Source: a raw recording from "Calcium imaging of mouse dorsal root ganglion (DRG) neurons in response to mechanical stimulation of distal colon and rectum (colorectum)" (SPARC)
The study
The authors keep DRGs connected to the distal colon and rectum ex vivo, stimulate the colorectum mechanically (distension, mucosal shear) and chemically, and record sensory neurons to characterise their sensitivity and locations in the ganglia.

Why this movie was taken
It is one of many recordings collected across ganglia, mice and stimuli, not chosen for what it shows. It films the T13 ganglion of a female mouse, 18.5 weeks, zymosan group (treatment not explained). VGLUT2 sensory neurons express GCaMP6f (brighter when calcium rises); only a small share of a ganglion's neurons serve the colon. The stimulus, read from the file name, is probably graded distension, 15 to 60 mmHg; onset times are not recorded. Top: widefield fluorescence, reduced in size. Bottom: same field, aligned, each spot's rise over its baseline relative to its surroundings (black none, white 4%), lightly smoothed; it hides changes shared by the whole field, and movement, focus shifts, debris or dust can light it up. 175 frames, 0 to 34.8 s, about 0.2 s apart; one frame in 12 was kept, so brief events can be missed. Scale not recorded; the record's pixel size and frame rate do not fit this file.

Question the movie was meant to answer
Do any neurons in this ganglion change their calcium signal during the recording, and if so, where and when?

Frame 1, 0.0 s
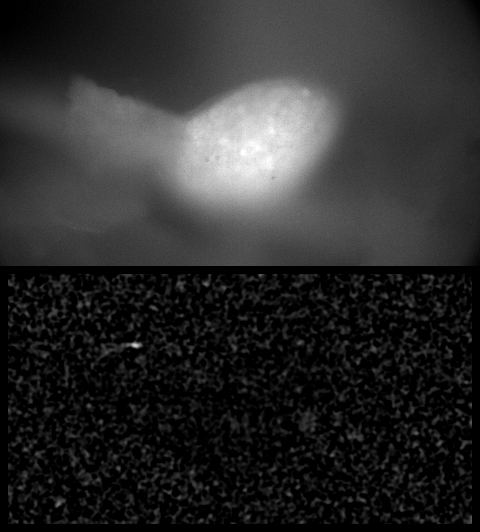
The ovoid body is the T13 dorsal root ganglion, a packed cluster of sensory cell bodies, with a paler band of nerve or root tissue joining it on one side. Each neuron sends one axon branch to the periphery and another to the spinal cord; thoracolumbar colonic afferents reach the distal colon through splanchnic nerves, whereas the rectum is served by pelvic ones (PMC9475039). In colonic afferents, stretch opens mechanically gated channels in endings in the gut wall. If the resulting spikes invade the soma, voltage-gated calcium channels open and GCaMP6f brightens, typically rising within a fraction of a second and decaying over a second or so. Graded distension, if that is the stimulus here, would test which few cells serve the colon and at what pressure they are recruited.

At this moment the ganglion shows no clear neuronal response. Its patchy glow is mostly resting GCaMP6f, perhaps with autofluorescence, blurred by out-of-focus cells, so a brighter soma may simply hold more indicator. In the relative-rise map, one faint, diffuse patch lies near the ganglion's margin, on the side away from the nerve. It is about three times as wide as the somata resolved in the ganglion, so if it is a neuron with raised calcium it probably lies below the focal plane. The strongest signal, a short streak, lies outside the ganglion, beside the nerve's edge, where no cell bodies are expected, so it is probably debris or loose tissue moving.

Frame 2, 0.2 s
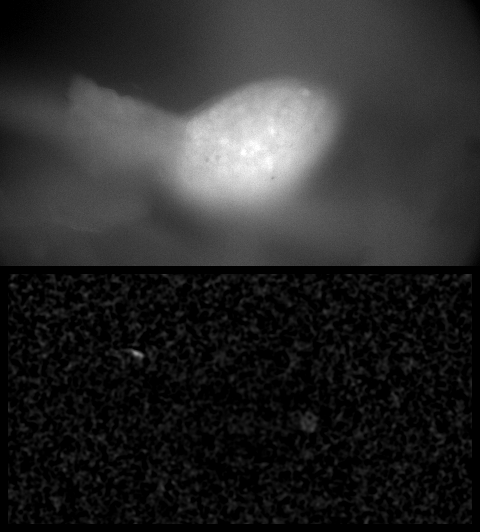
The ganglion as a whole stays quiet, but one neuron may be holding slightly raised calcium. The faint, diffuse patch near the margin away from the nerve persists in the same place and now stands out better from its surroundings, which random noise would be unlikely to do. Much of that gain comes from a quieter background, so it does not show that calcium rose during this interval. Its width, about three times that of a resolved soma, suggests a deeper cell whose light is spread by the tissue. If so, it could be firing at a low rate or still clearing calcium from spikes before the recording began; a slow tilt of the tissue near this edge remains possible. Nothing yet ties it to the colon or to distension.

The streak beside the nerve has shifted toward the nerve's edge and changed shape within 0.2 s, and a faint speck lies there in the raw image. Calcium in a fixed soma would brighten or fade in place, so this is moving material, debris or loose tissue.

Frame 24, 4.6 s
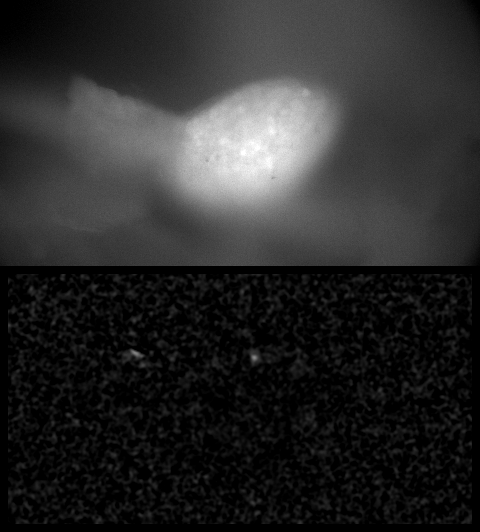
A second candidate neuron has probably become active, while the first patch is returning toward rest. A compact, soma-sized spot appears just inside the ganglion's upper border between 2.4 and 2.8 s, dims by roughly a third around 4.0 s and climbs again by 4.6 s, all in one place. A fixed site that rises within half a second and then wavers without going out fits calcium entering a soma during repeated, irregular spikes. In other DRG recordings GCaMP6f follows single spikes up to about 4 Hz and reports faster firing as a raised level (PMC6513768). No matching cell stands out in the raw image, and the spot lies by the ganglion's edge, where movement would show most. But the ganglion neither shifts nor sharpens measurably as it appears, so movement is the weaker explanation.

The first patch, away from the nerve, is strongest near 2.0 s, then weakens unevenly to about half by 4.6 s. Calcium clearance after earlier firing would explain this. The two changes need not be linked, and without stimulus timing neither can be assigned to distension.

The streak beside the nerve flicks back and forth over a short range without travelling away, as a tethered fragment or loose tissue would.

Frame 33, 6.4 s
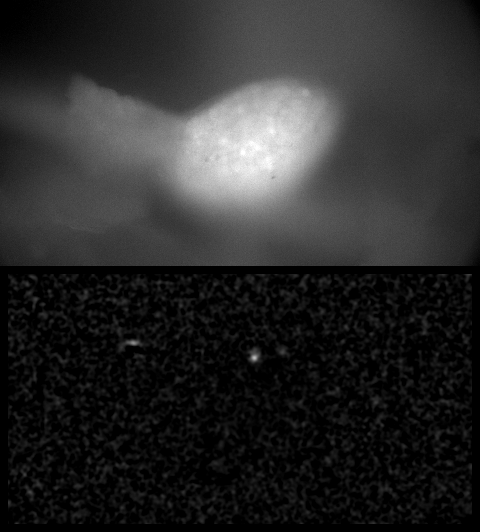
The candidate neuron just inside the ganglion's upper border is still active and probably accumulating calcium. Its spot never moves or disappears: it holds to about 5.2 s, dips slightly near 5.6 s, strengthens at 6.0 s and is brightest at 6.4 s. GCaMP6f decays within a second or so after brief firing, so a signal lasting more than three seconds and then climbing suggests repeated spikes that keep calcium entering faster than pumps and buffers clear it. A sustained, growing discharge would suit a slowly adapting afferent under rising pressure, but without stimulus timing that is a guess, and ongoing spontaneous firing would look the same.

A fainter patch appears around 6.2 to 6.4 s farther along the same border, away from the nerve. It could be another neuron starting to fire, but it is brief and weak, and its place at the rim also allows slight tissue tilt or movement. The first patch has sunk to a trace, last seen near 6.0 s, in keeping with slow calcium clearance.

The streak beside the nerve keeps jumping and reshaping, unlike the fixed spot.

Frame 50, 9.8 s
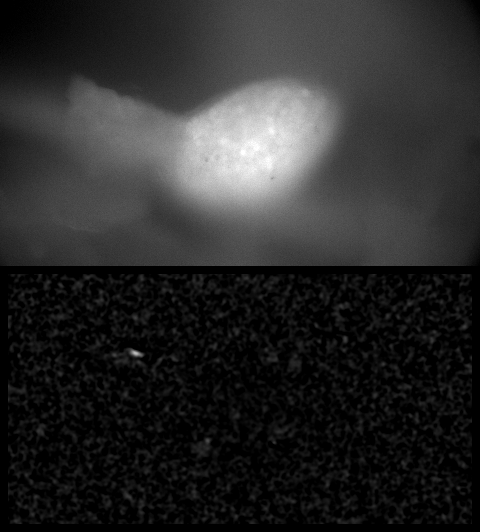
The neuron just inside the ganglion's upper border has probably stopped firing, or slowed sharply, and is clearing its calcium. Its spot stays in place and dims steadily from 6.4 s, is barely visible at 8.2 s and is lost by 8.6 s. A fade over about two seconds fits pumps and buffers removing calcium once spike-driven entry falls, and the ganglion stays equally sharp meanwhile, so a real response of roughly five and a half seconds is more likely than a focus change. Whether distension eased, the ending adapted or a spontaneous burst ended cannot be told. The fainter neighbour on that border is gone by 7.0 s, so it was probably not the start of sustained firing.

As the border cell falls silent, another neuron probably fires a short burst. A compact spot in the lower half of the ganglion, toward the nerve, lights at 8.0 s, peaks at 8.2 to 8.4 s and is gone by 9.0 s, the quick rise and decay expected of a few spikes. From about 9.4 s the same spot returns faintly, now with a wider, dimmer patch just beyond it toward the lower margin, perhaps a deeper cell.

By 9.8 s other faint patches appear, one near a dark speck that contains no neuron, so slight tissue movement may explain those.

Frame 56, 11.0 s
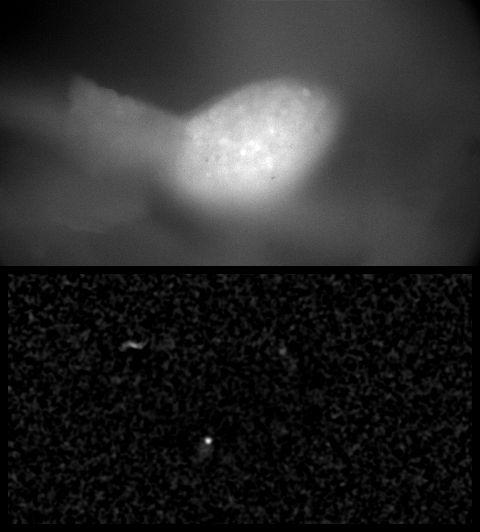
A neuron in the lower half of the ganglion, toward the nerve, has very probably begun sustained firing, giving the most convincing calcium response so far. The compact spot that flashed briefly before is faint at 9.8 s, climbs through 10.0 and 10.2 s, and stays bright from about 10.4 to 11.0 s without moving, its raw fluorescence about 5% above its surroundings' baseline. GCaMP6f reports a single brief burst faster than this, so a climb over more than half a second, then a hold, suggests spikes continuing to load the soma with calcium, with entry roughly balanced by removal.

The signal near the dark speck has gone while this spot grew, which sets it apart from tissue movement. The wider, dimmer patch beside it was present before the climb and strengthens by 11.0 s; because it came first it is more likely a deeper neuron than light scattered from the bright soma.

The border neuron has not resumed. Farther along that border a faint patch returns for under a second around 10.8 to 11.0 s, where one appeared at 6.4 s: a weakly firing cell or the rim moving. A distension-driven afferent would fit the new response, but so would spontaneous firing.

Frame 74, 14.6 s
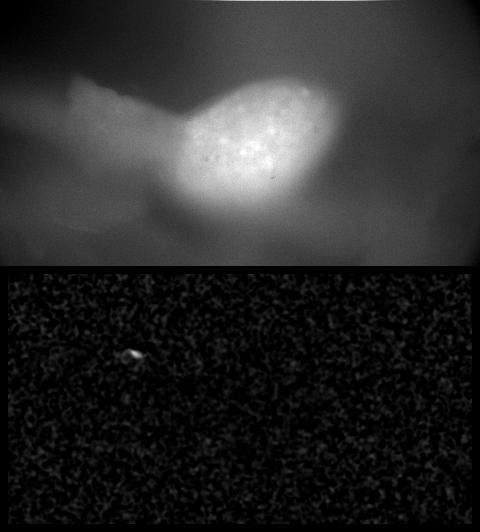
The neuron in the lower half of the ganglion, toward the nerve, has probably stopped firing and cleared most of its calcium, ending a response of about three seconds. Its spot peaks at 11.2 s, is still strong at 11.6 s, drops to a trace by 12.2 s, rebounds at 12.8 to 13.0 s and is lost by about 13.6 s, all without moving. Once spikes stop, voltage-gated calcium channels close, and pumps and buffers pull calcium down, so GCaMP6f dims. The small rebound, clearly above the noise, is probably a few late spikes. The ganglion holds its position and sharpness through the loss, so a focus shift is unlikely.

The wider, dimmer patch beside the spot fades with it and rebounds with it. Scattered light could do that, but the patch appeared before the spot, so a deeper cell driven at the same time is also possible. No other neuron is clearly active by 14.6 s, and the faint patch near the upper border does not last. Such a brief discharge would suit a rapidly adapting afferent, the end of a stimulus step or a spontaneous burst; timing cannot separate them.

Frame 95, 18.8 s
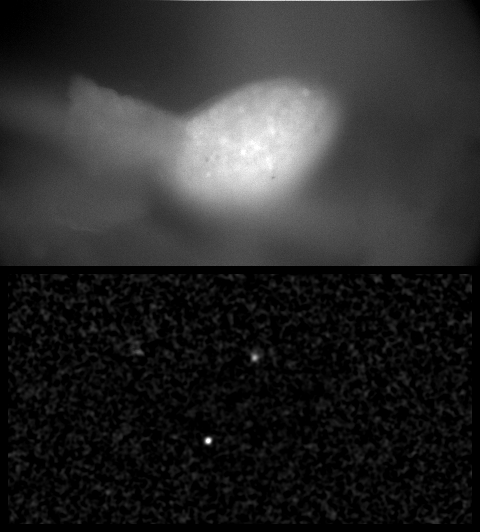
A neuron in the lower part of the ganglion, toward the nerve, is very probably firing strongly, and a second neuron just inside the upper border joins about a second later. Both lie exactly where earlier responses occurred, so these are almost certainly the same two cells becoming active again.

After a weak flicker near 14.8 s and a quiet spell to 16.0 s, the lower cell is faint at 16.4 s, bright by 17.4 s, highest at 18.0 to 18.2 s, about 10% above its baseline, and down by roughly a third at 18.8 s. A matching bright soma, absent at 14.6 s, now shows in the raw image while neighbouring cells look unchanged, which makes a focus shift unlikely. Spikes have loaded this soma with calcium again, and entry is probably already easing by 18.8 s. The border cell is absent at 17.4 s, faint by 17.6 to 18.0 s and stronger at 18.8 s, so its calcium is still high while the lower cell's falls.

A shared stimulus reaching afferents with different thresholds could stagger them this way, but independent spontaneous bursts could also overlap. Nothing shows that either cell serves the colon.

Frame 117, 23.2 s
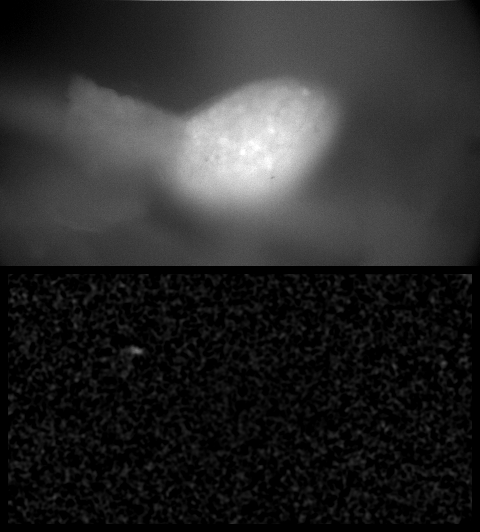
Three neurons now have raised calcium in overlapping turns, and all three fade over the same second. The lower cell, toward the nerve, is past its peak and still falling; the cell inside the upper border peaks around 19.4 s and eases by 20.2 s. A third cell, inside the half away from the nerve, gives a small rise at 19.2 to 19.6 s, then jumps to about 5% within half a second at 20.2 s and is back to a trace by 21.0 s, the shape of a brief burst of spikes followed by GCaMP6f decay. It lies well inside the ganglion and is compact, so it is not the diffuse patch seen near the margin at the start.

From 20.4 to 21.0 s the three signals drop together, yet their peaks are about a second apart and each looks like its own clearance: the third burst was already over, and the border cell leaves a weak tail past 22 s. A shared cause, such as distension easing, would suit the coincidence but is not required. The ganglion holds its position and sharpness through the fade, so a focus shift is unlikely. The lower cell flickers weakly near 22.2 s; otherwise all are silent by 23.2 s.

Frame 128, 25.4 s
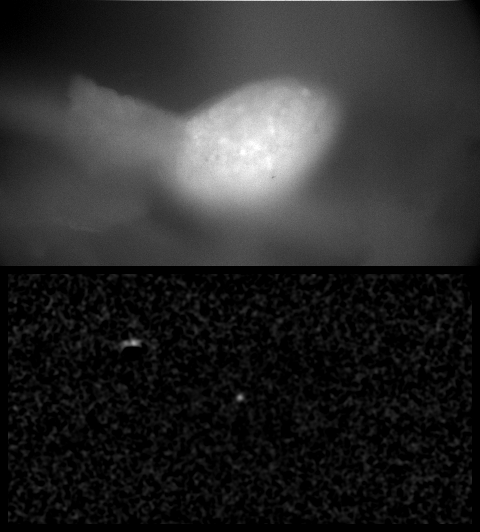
A neuron deep in the middle of the ganglion, slightly toward the nerve, is very probably starting to fire, ending the quiet that followed the earlier responses. Its spot is absent through 24.0 s, emerges at 24.2 to 24.6 s, is a faint patch at 25.0 s and compact and brighter by 25.4 s, all in one place. A climb over more than a second suggests successive spikes opening voltage-gated calcium channels faster than the soma can clear the calcium. It lies well away from the lower cell, nearer the ganglion's centre, so it is a different neuron.

The loose tissue beside the nerve jumps at 25.4 s, but the ganglion itself moves by only a few per cent of a soma's width and does not sharpen, and the spot was already rising, so movement or refocusing is an unlikely cause.

The border cell and the cell away from the nerve stay silent; the lower cell gives only a faint flicker near 24.4 s. One cell starting almost alone could be a new stimulus step reaching the lowest threshold first, or spontaneous firing.

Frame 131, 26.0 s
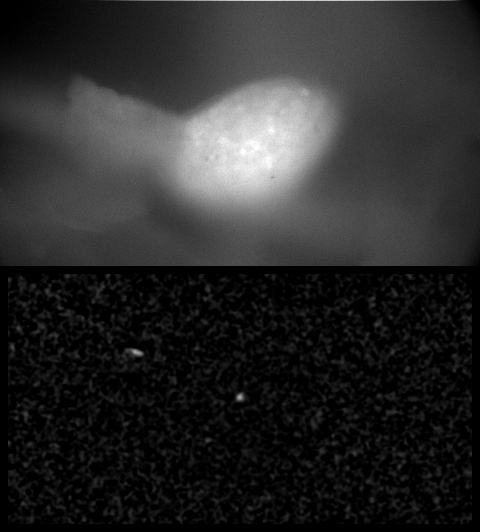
The neuron in the middle of the ganglion is probably still firing, holding its calcium high and adding slightly more. Its compact spot keeps its place at every step, is a little stronger by 25.8 s and stays so at 26.0 s. The early climb has therefore slowed toward a near-plateau, as expected when spike-driven entry through voltage-gated channels roughly balances removal by pumps and buffers. The loose tissue beside the nerve jumps and reshapes between 25.6 and 25.8 s without disturbing this spot, which further separates it from movement.

A faint speck appears at 25.8 s and remains at 26.0 s at the site of the lower cell, toward the nerve. That cell is probably beginning to fire again, though so far weakly. The border cell and the cell away from the nerve stay silent, so this is still essentially a one-neuron response, and whether distension drives it remains unknown.

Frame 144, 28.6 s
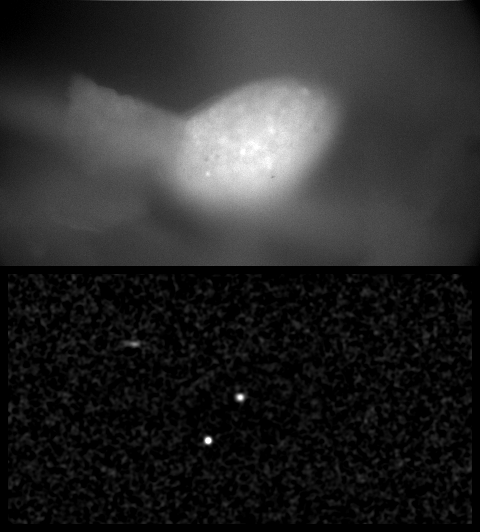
Two neurons are now firing together, and a third briefly joins them. The one in the middle of the ganglion gains further calcium, and the lower one, toward the nerve, comes in with a strong response. The faint speck at 26.0 s weakens at 26.2 s, but the same site is clear by 26.6 to 26.8 s, roughly holds to 27.8 s, then climbs again to 28.6 s, about 9% above baseline. A matching soma, not evident at 26.0 s, now stands out in the raw image, which strongly supports calcium entry. The second climb suggests firing sped up again. The site matches the earlier lower cell.

The central cell brightens again to about 27.2 s and then stays level near 5%, so its pause at 26.0 s was followed by stronger, steady firing.

The neuron in the half away from the nerve that burst near 20 s fires again: its spot stirs at 26.4 s, peaks at 27.2 to 27.4 s and is gone by 27.8 s, the same small rise before a short burst as last time. The border cell stays silent. Staggered recruitment with sustained firing would suit rising distension, but coincident spontaneous bursts remain possible.

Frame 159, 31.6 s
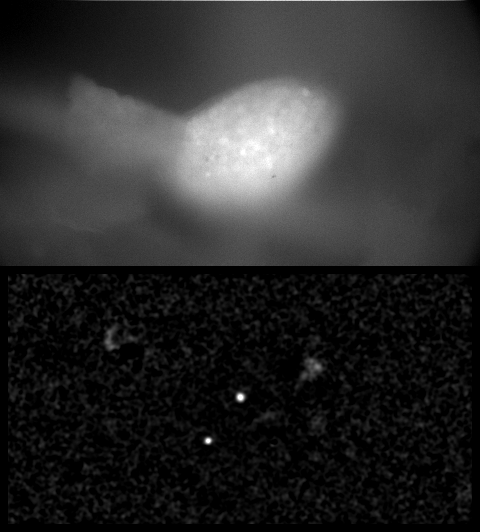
Two neurons keep firing, the central cell steadily and the lower cell in waves. The central cell's discharge has now lasted more than seven seconds since onset with no sign of adaptation: its raw fluorescence creeps up from about 5.5% to 6.5% above baseline. The lower cell dims after 28.6 s and is weakest around 29.4 to 30.0 s, when it still keeps more than half its rise, then recovers to a second peak near 30.8 s and eases again by 31.6 s. Its spike rate probably fell from the early peak and then picked up again, with calcium entry and removal shifting in balance. That could be an afferent following changes in wall tension under held distension, but irregular spontaneous firing would also fit.

The broad patch that appears at 31.4 to 31.6 s near the upper margin, away from the nerve, is wider than one soma and ragged, with a dark flank. It arises as the loose tissue beside the nerve is pulled aside, the dark speck in the ganglion shows a shift and other faint smears appear, so a small local tissue movement is likelier than new firing.

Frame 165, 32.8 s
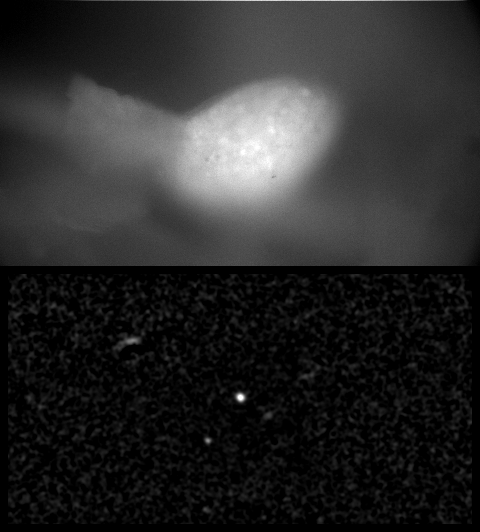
The two active neurons now part ways: the lower cell, toward the nerve, is probably slowing or falling silent and clearing its calcium, while the central cell keeps firing. The lower cell's spot dims smoothly and in place from 31.6 s to about half by 32.8 s, and its soma no longer stands out in the raw image. A decline over more than a second fits pumps and buffers outpacing a dwindling calcium entry. The central cell's raw fluorescence stays level at 6 to 7% above baseline and the ganglion is no softer, so neither a shared cause nor focus explains the fade. The lower ending may adapt sooner or need more pressure, or each cell may fire independently.

The ragged patch near the upper margin shrinks and is nearly gone, consistent with movement. A faint soma-sized patch beside the central cell, away from the nerve, is clearest around 32.2 to 32.6 s, then weakens. It began as a smear during the same movement, but it peaks later and is more compact than the ragged patch, so a neuron firing weakly is plausible.

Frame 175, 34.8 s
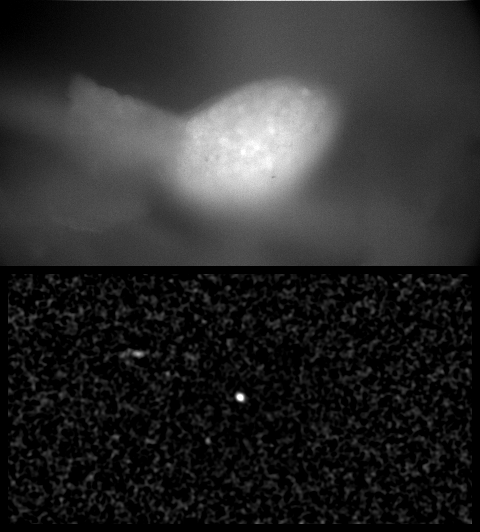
The lower cell, toward the nerve, very probably fires one more short burst, while the central cell continues its long discharge. The lower cell's calcium falls to about a fifth of its earlier peak by 33.2 to 33.4 s, climbs in place at 33.8 s, peaks around 34.2 s, when its soma faintly stands out again in the raw image, and is falling steeply by 34.8 s. So its fade at 32.8 s led to a pause, not lasting silence. The last map is noisier, which may exaggerate the final drop.

The central cell is now brighter than at any earlier moment, more than ten seconds after onset, which suggests persistent spiking with calcium still accumulating slowly. The patch near the upper margin is gone and the one beside the central cell has faded, so neither was sustained firing.

Overall, at least four neurons here change their calcium: the lower, border and central cells and the one away from the nerve, three of them more than once. One tonic and several bursting cells could be afferents with different adaptation, but stimulus timing is needed to link any of them to distension.

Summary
Sensory neurons in the T13 ganglion carry signals from peripheral endings. When spikes invade a soma, voltage-gated channels admit calcium and GCaMP6f brightens; pumps and buffers then restore baseline. Most of the ganglion shows no detectable change throughout, while a few fixed, soma-sized sites rise and fall. A neuron just inside the upper border is active from about 2.4 to 8.4 s and again near 17.6 to 21 s. A lower neuron, toward the nerve, flashes at 8.0 to 8.6 s, responds at about 9.6 to 13.4 s, 16.4 to 21 s and 26.6 to 33 s, then briefly near 34.2 s. A third neuron, in the half away from the nerve, fires short bursts near 20.2 and 27.2 s. A central neuron starts near 24.2 s and climbs to its highest level at the end, probably through continued spiking. A diffuse patch near the margin, fading over the first seven seconds, may be a deeper cell. The streak beside the nerve is probably loose tissue. Whether distension drives any of these cells is unknown.

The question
Yes: at least four neurons change their calcium, by about 4% (border) to 10% (lower) above local baseline, in both the map and the raw fluorescence. The lower cell even shows as a soma in the raw image at 18.8 and 28.6 s. The ganglion's position and sharpness barely change during these events. In three other recordings of the same field, two of probable distension and one of mucosal shear, the border and lower cells are active again; the third cell is active in at least the shear recording, and the central cell in none. Other faint patches may be deeper cells or movement. The count is a minimum, because out-of-focus cells, brief events and field-wide changes can be missed. The cause remains unanswered.

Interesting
1. The lower cell responds repeatedly at irregular intervals (peaks near 8, 11, 18, 28.6 and 34.2 s), while the central cell stays high for over ten seconds. They could be phasic and tonic afferents, or one could fire spontaneously. The difference is certain, its meaning is not. Repeated pressure steps with logged timing, then nerve block, would test this.

2. Three cells peak about a second apart (18.2, 19.4 and 20.2 s), then fade over the same second. Falling pressure or the end of a gut contraction could explain it; so could three bursts that happened to overlap. In colitis models satellite glia become more coupled and neurons more excitable (PMC4602093), which might link cells, but nothing here reports it. I am fairly sure of the fade and unsure of its cause. Gut pressure recording and gap-junction blockers could separate these.

3. The cell away from the nerve gives two short bursts here but fires repeatedly, then for several seconds, in the mucosal shear recording. It could be one of the afferents that answer both shear and distension, known in lumbosacral ganglia (PMC6513768), or be spontaneously active. The central cell responds only in this recording, so it is not a reliable distension responder. This rests on single runs. Repeats of each stimulus, retrograde tracing and comparison with saline mice would test it and any zymosan effect.

